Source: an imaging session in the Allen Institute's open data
# When the picture stops changing, inhibition in a running mouse's visual cortex changes hands

A mouse that is still learning a task licks too often. In this task every premature lick postponed the next stimulus, so the animal ended up facing the same motionless stripes for as long as 113 seconds. Its impatience produced an experiment that nobody had planned: what do the inhibitory neurons of visual cortex do when a picture simply stays?

They did not settle. For the first 20 seconds or so, two opposed groups of interneurons were both moderately active. Then, if the mouse was running, the larger group took over and the smaller fell to near its baseline, a milder form of what they did when the picture was removed altogether. A new picture usually restored the balance. Yet the population never lost track of the stripes. It went on signalling their orientation and, apparently, even their position.

## The circuit and the experiment

Cortical inhibition comes from several families of cells. From other work, parvalbumin (PV) cells inhibit the bodies of excitatory neurons and somatostatin (SST) cells inhibit their dendrites. Cells that make vasoactive intestinal peptide (VIP) are concentrated in the upper layers, and they inhibit SST cells and are inhibited in return. Layer 1 has sparse interneurons of its own.

In this male mouse, inhibitory neurons of all families carried the calcium indicator jGCaMP8s, so the family of any one cell is unknown. Eight planes of primary visual cortex, each 400 µm wide and from 26 to 324 µm deep, were imaged about 11 times a second for an hour. The top plane stands here for layer 1. The planes yielded 427 distinct, active cell bodies. Activity is given as ΔF/F, the fractional rise of fluorescence above a cell's baseline.

The task was an early stage of change-detection training. A static grating stayed on the screen until it switched between vertical and horizontal, and a lick within a second of the switch earned water. Each orientation came in two versions, here called A and B, which were half-turn rotations of each other and presumably had their light and dark stripes in different places. The grating changed 213 times, after a median of 11 seconds.

After a poor start, the mouse was engaged between minutes 11 and 44, when it licked about once a second and caught 68 of 77 changes. Its habitual licking alone would have caught about 40%. In the last 16 minutes it largely gave up, caught 12 of 89, and tripled its mean running speed, from 7 to 22 cm/s.

## 1. Removing the grating exposes two opposed groups

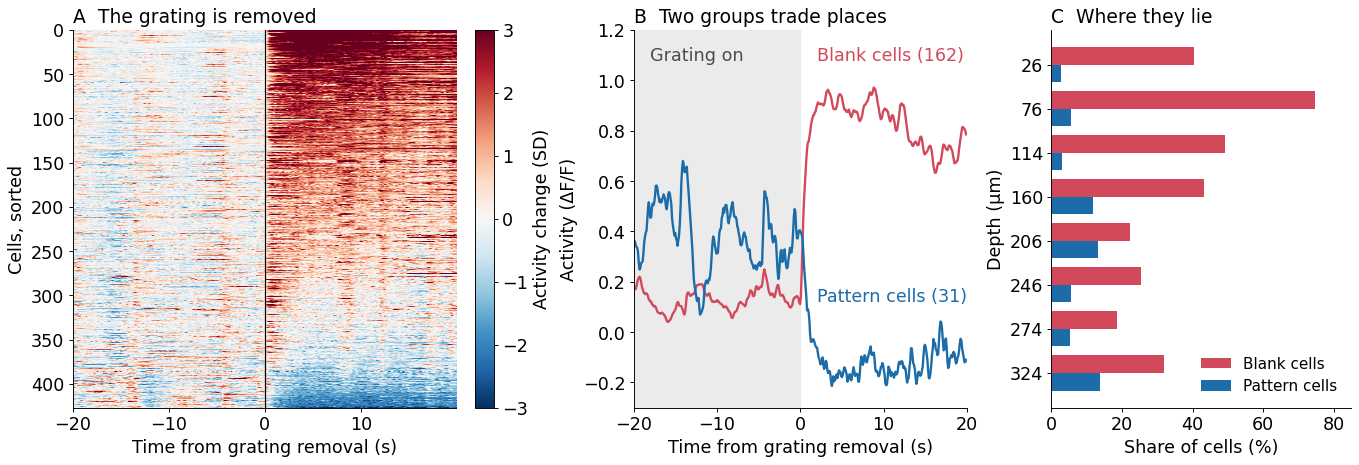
When the task ended and the screen went blank, most of the inhibitory population became more active. In 162 cells (38%) the rise exceeded their ordinary fluctuations. These "blank cells" went from 0.13 to 0.89 ΔF/F, covered half that distance within half a second, and stayed high for the remaining 20 seconds. Another 31 cells (7%), the "pattern cells", dropped from 0.38 to below baseline. At a typical moment in the task only 11 cells moved this far in either direction, although the largest swings moved as many as the removal did.

The mouse ran through the transition, at 37 cm/s before and 31 cm/s after. The surrounding mesh of axons and dendrites brightened equally around both groups, so stray light from it cannot explain their opposite signs.

Blank cells made up 61% of the cells at 76–114 µm but 24% of those at 206 µm and below. Of the 31 pattern cells, 25 lay at 160 µm or deeper. This single event also predicted how the cells had treated the preceding 213 changes. Pattern cells answered a change with a burst of 0.17 ΔF/F, and blank cells with only 0.02.

Other work has shown that high-contrast gratings drive SST cells and suppress VIP cells (Millman et al., 2020, eLife). The best guess is therefore that the blank cells are rich in VIP cells and the pattern cells in SST cells. A blank screen is not enough on its own, however. Before the task, with the mouse walking slowly, blank cells reached only 0.16, and the first gratings lowered them only slightly. Their large final response probably includes a rebound from an hour of gratings, or depends on higher arousal.

## 2. An unchanging grating slowly tips the same balance

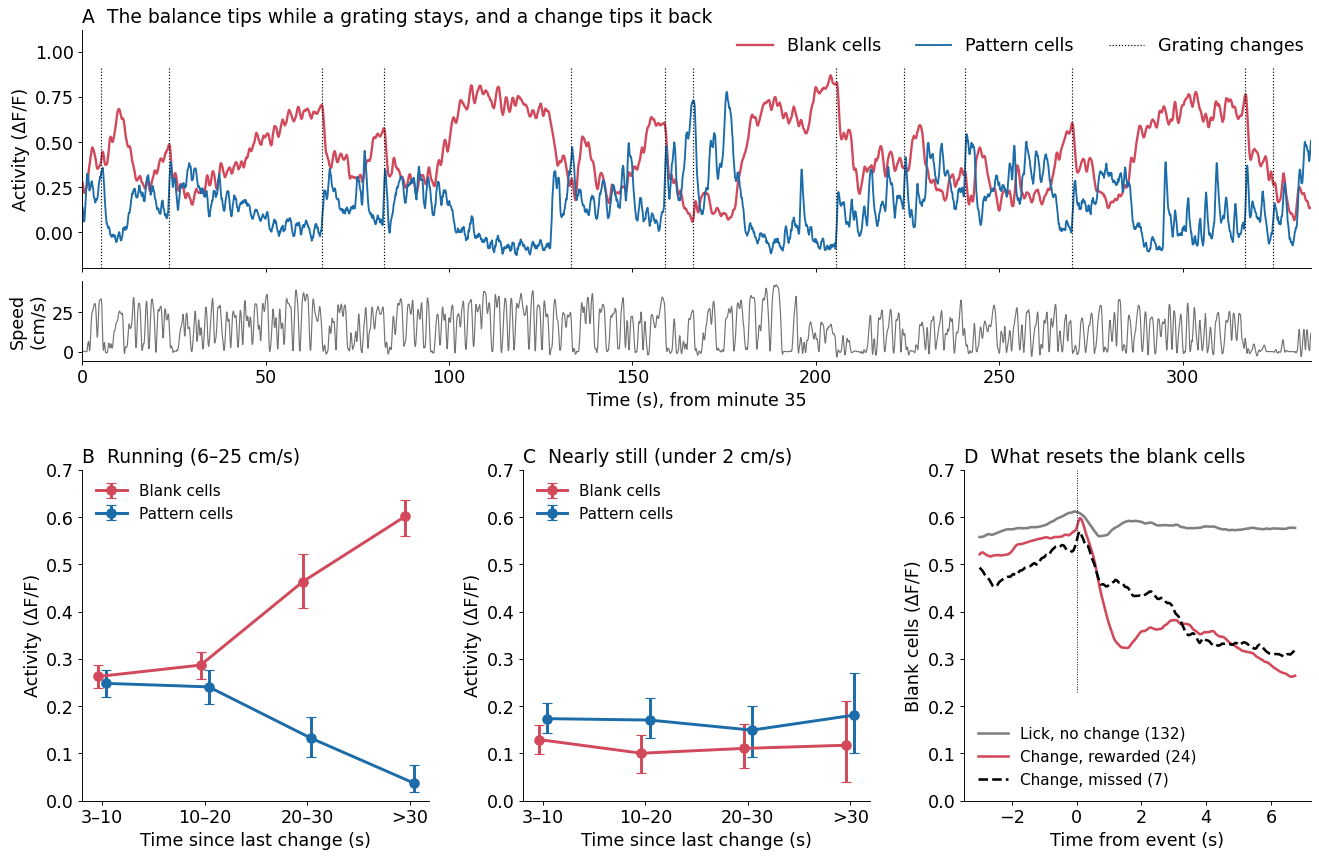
While the mouse ran at moderate speed, blank cells averaged 0.26 ΔF/F between 3 and 10 seconds after a change, and 0.29 between 10 and 20 seconds. They then climbed to 0.46, and beyond 30 seconds to 0.60. Pattern cells went the other way, from 0.25 to 0.04 (panel B; bars are 95% intervals). Mean speed was the same early and late, about 12.5 cm/s. Both shifts appeared in all 13 presentations that included running both early and late, and under both orientations. The exchange was unequal. Cells in neither group also rose on average, so the mean of all interneurons grew from 0.27 to 0.44.

The timing varied between episodes (panel A). In the 14 long presentations in which blank cells reached a high plateau, they arrived after 15 to 48 seconds, with a median of 27. The final climb took a median of 4 seconds, but ordinary fluctuations riding on a slow ramp would be as quick, so it need not be a true switch. Brief surges also came under recent gratings. During running, blank cells exceeded 0.5 for 6% of the time under a grating younger than 20 seconds, against 84% beyond 30 seconds.

In a nearly still mouse nothing tipped. Blank cells stood at 0.13 early and 0.12 late (panel C). Yet prolonged running was not sufficient either. After more than 30 seconds of sustained running, they averaged 0.28 if the grating was recent and 0.59 if it was old. Nor was a long wait for water sufficient: with a recent grating and no reward for over 30 seconds, mostly outside the engaged period, they averaged 0.24. A lasting takeover needed an old picture and a moving animal together.

One guess is that adaptation acts on mutual inhibition. As the visual drive to the pattern cells weakens, their hold on the blank cells would loosen. If running is exciting the blank cells at that moment, they would escape and suppress their rivals. Fatigue alone is not enough, since pattern cells did not decline in a still mouse. In other mice, SST responses mostly declined during 10 seconds of a drifting grating while VIP and PV responses grew (Heintz et al., 2022, Nature Communications). This session suggests a slower version of that exchange, although it tested no connection directly.

## 3. A new grating resets the balance

Thirty-two changes arrived while the blank cells were high. After 30 of them the cells fell, on average from 0.55 to 0.31 within about five seconds (panel D), and the fall was as large when the mouse was running afterwards. From equally high moments without a change they fell by only 0.01–0.03. Pausing to lick at an unchanged grating also did little, taking them from 0.60 to 0.58. Slow drift of the recording could not produce such repeated resets.

Pattern cells recovered at once. Their burst was twice as large after a grating older than 20 seconds as after one younger than 10 seconds (0.25 against 0.12). Most brief gratings came during the late fast running, but the difference held in the first 44 minutes too (0.26 against 0.16). These cells had apparently tired of one picture while remaining fully responsive to the next, as expected if their inputs adapt.

Whether vision alone does the resetting is less certain, because most of these changes brought water. Seven missed changes gave a similar average fall, but most of them ended brief surges that tended to fade anyway. Two, both after long waits, gave no fall. Some episodes also ended with no change at all, perhaps when an eye movement refreshed the image.

The tipped state did not blind the animal. During its engaged period it caught all 20 changes that arrived with the blank cells high, and 48 of the other 57. The seven misses came before or after that period. VIP cells are known to ramp up when an expected image is omitted in later stages of this task (Garrett et al., 2020, eLife). One guess is that the takeover serves a similar end, lifting dendritic inhibition while the cortex waits for something new.

## 4. Movement amplifies a contest that spans the whole field

Running raised activity in 362 cells (85%) and lowered it in only 9. The population mean rose from 0.08 to 0.32 ΔF/F. Very little movement was needed. Under a recent grating, activity was 0.03 in complete stillness, 0.20 during shuffling at 1–3 cm/s, and 0.25–0.28 at all higher speeds. Such early saturation suggests a signal of arousal more than a measure of speed. Layer 1 cells even declined in fast running. Late in the session they averaged 0.29 at a slow walk and 0.14 above 25 cm/s, while cells at 246–274 µm rose from 0.27 to 0.36.

Movement was the largest measured influence, predicting 17% of an average cell's variance in held-out stretches of the session. The identity of the grating and its age each added about 6%. The brief response to the change itself added less than 1%.

Running excited most members of both opposed groups, and it enlarged the swings between them by about two-thirds. Their mean activities were strongly opposed during running (correlation −0.72) and only weakly at rest (about −0.2). At rest, however, the whole population rose and fell together, which masked the rivalry. After allowing for the activity of the remaining cells, the groups were equally opposed in both states (about −0.8). Locomotion is known to boost both VIP and SST responses, with the stimulus deciding which benefits (Dipoppa et al., 2018, Neuron). Here it seems to strengthen an opposition that is already present.

The contest had no visible local structure. Cells in one plane were correlated at 0.31 whether they lay under 50 µm or over 300 µm apart. Blank and pattern cells opposed each other as strongly beyond 250 µm (−0.18) as within 100 µm (−0.15). Depth mattered more, with correlations falling to about 0.2 for cells 200 µm or more above one another, or 0.25 without the loosely coupled cells of layer 1. Shared inputs that differ by layer, acting on different mixtures of cell types, would give this arrangement.

## 5. Interneurons hold a lasting signal of orientation, biased to horizontal at depth

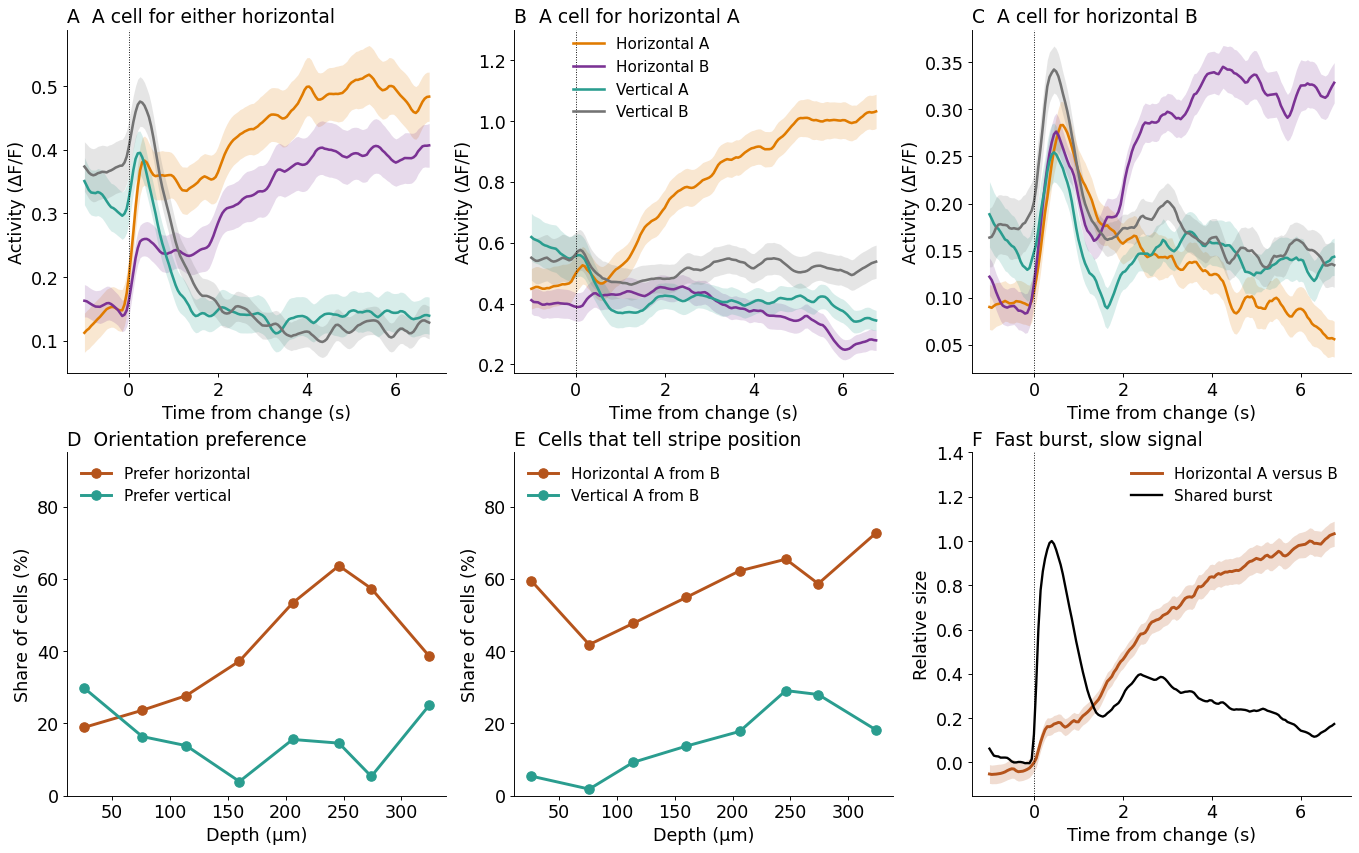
Between 3 and 6.5 seconds after a change, 237 cells (56%) still distinguished horizontal from vertical, after allowing for running and licking. The typical difference was 0.09 ΔF/F. Part of this was a preference for one particular grating, since only about 120 of these cells clearly showed it with both horizontal versions. Horizontal won by 176 cells to 61, and this bias belonged to particular depths (panel D). At 246–274 µm, 78 cells preferred horizontal and 12 vertical. In the top three planes the count was a nearly even 38 to 29.

The population identified the orientation on 212 of 213 held-out presentations, and the top three planes alone did as well. Running and licking predicted it at chance. The signal was about half as large in a still mouse as in a running one, but it did not fade with time. It gave the right answer for all 25 gratings that lasted 30 seconds. It did so too in all 20 episodes in which the blank cells had taken over.

The tipped state is therefore not a true return to a blank screen. In a running mouse the inhibitory network carries two messages at once: what the picture is, and whether it has grown old. PV cells are known to be broadly tuned, yet to connect most strongly with excitatory neighbours whose responses resemble their own (Znamenskiy et al., 2024, Neuron). The horizontal bias may be inherited from such partners, which were not recorded here.

## 6. Many interneurons tell apart two gratings of the same orientation

A cell that pools many excitatory neighbours might be expected to ignore exactly where the stripes fall. Yet 244 cells (57%) distinguished horizontal A from horizontal B, presumably by stripe position (panel E), with a typical difference of 0.13 ΔF/F. That is as many cells as distinguished horizontal from vertical, and a larger difference. Shuffling the two versions typically left no such cells.

Preferences ran both ways, with many cells favouring each version (panels B and C show strong examples). They were similar in the earlier and later parts of the session (correlation 0.69), and the population identified the version on all 106 held-out horizontal presentations. Neighbours were only slightly alike. Pairs within 50 µm shared a preference 61% of the time, against 54% beyond 200 µm. One guess is that each cell samples its own small set of inputs sensitive to light and dark.

This signal grew slowly (panel F). It had 18% of its eventual size after one second, half after about two, and 92% after five. The rise was just as slow when the mouse ran without pausing. When the grating was replaced, the signal halved in half a second, so a sluggish indicator is an unlikely full explanation. Gradually strengthening input, or gradual release from other inhibition, could produce it.

Vertical gratings gave a much weaker version. Only 69 cells (16%) told A from B, and the population was right on 95 of 107 presentations. Head-fixed mice move their eyes mainly sideways (Zahler et al., 2021, eLife), which would shift vertical stripes across the retina while leaving horizontal ones in place. That explanation remains a guess, and two observations count against it. Responses to vertical gratings were no more variable from trial to trial. The vertical signal also nearly vanished at rest, when the eyes should be steadiest.

## 7. The burst at each change is fastest at depth and indifferent to the outcome

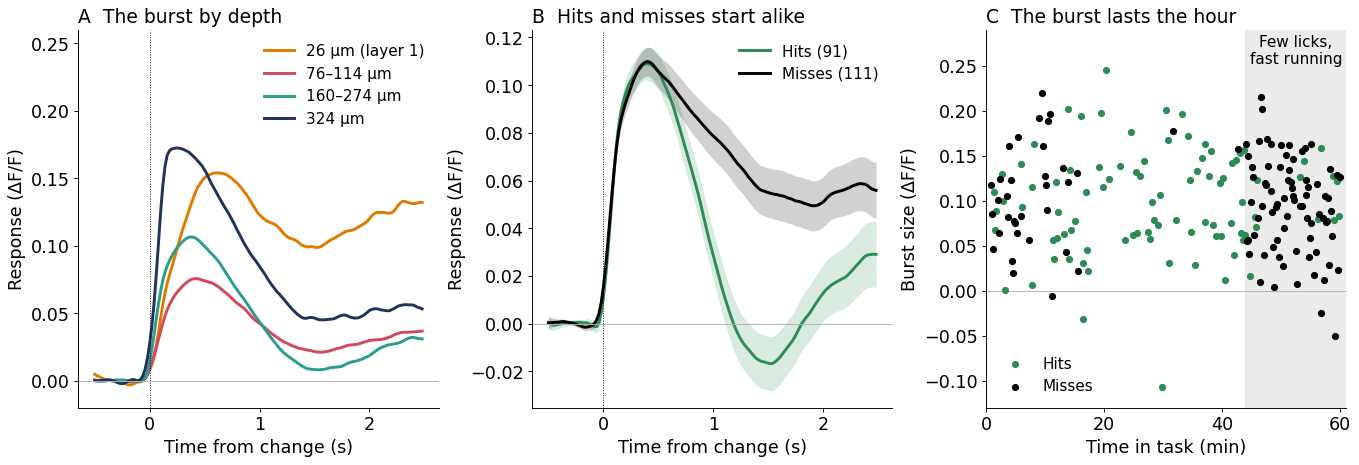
Each change evoked a burst lasting about a second. It excited 292 cells (68%) and suppressed 50 (12%), and 96% of the excited cells rose for both orientations. The burst persisted, at about half size, when the mouse neither moved nor licked, and sham changes evoked no clear response.

The share of excited cells rose from 40% at 76 µm to 86% at 324 µm, and the mean response over all cells grew about tenfold. Layer 1 broke this trend, with 62% of its cells excited and a large, lingering response (panel A shows excited cells only). Strongly responding cells reached half their peak in a median of 0.08 seconds in the deepest plane and 0.11 seconds below layer 1 as a whole. The 12 strong responders in layer 1 took 0.24 seconds. The order of cells was highly repeatable between separate sets of trials (rank correlation 0.90), although the middle planes formed no orderly sequence. This fits input arriving near layer 4, with layer 1 driven more by later feedback. Differences in calcium handling between cell types could contribute.

In the excited cells, the burst measured 0.098 ΔF/F on hits and 0.098 on misses. It hardly adapted over the hour, averaging 0.104 for the first 40 changes and 0.091 for the last 40, with no reliable trend. When the mouse gave up, these cells went on reporting the changes, so the lapse probably arose further along the path to action.

Hits and misses parted only after about half a second, when activity on hits dropped as the mouse stopped to drink. If it had been running, the population lay 0.10 below its starting level one to two seconds after a hit, and 0.03 above it after a miss. If it was already still, hits and misses were alike, both 0.05 above. The lull therefore seems to reflect the interrupted run more than the reward.

## What this session can and cannot say

These results come from one mouse and one hour. The two groups were defined by a single removal of the grating, though they behaved consistently through the rest of the session. The displayed images were not available, so the blank screen and the labels horizontal and vertical are inferred from the task's records. The mouse itself chose the long presentations by licking, and neither pupil size nor gaze was available. A slow change in arousal or in eye movements could therefore contribute to the takeover.

The direct test would be to hold a grating for a minute regardless of behaviour, track the eye, and identify the cells afterwards. The prediction is that, in a running mouse, VIP cells will take over from SST cells after about half a minute, while the population keeps reporting the stripes.

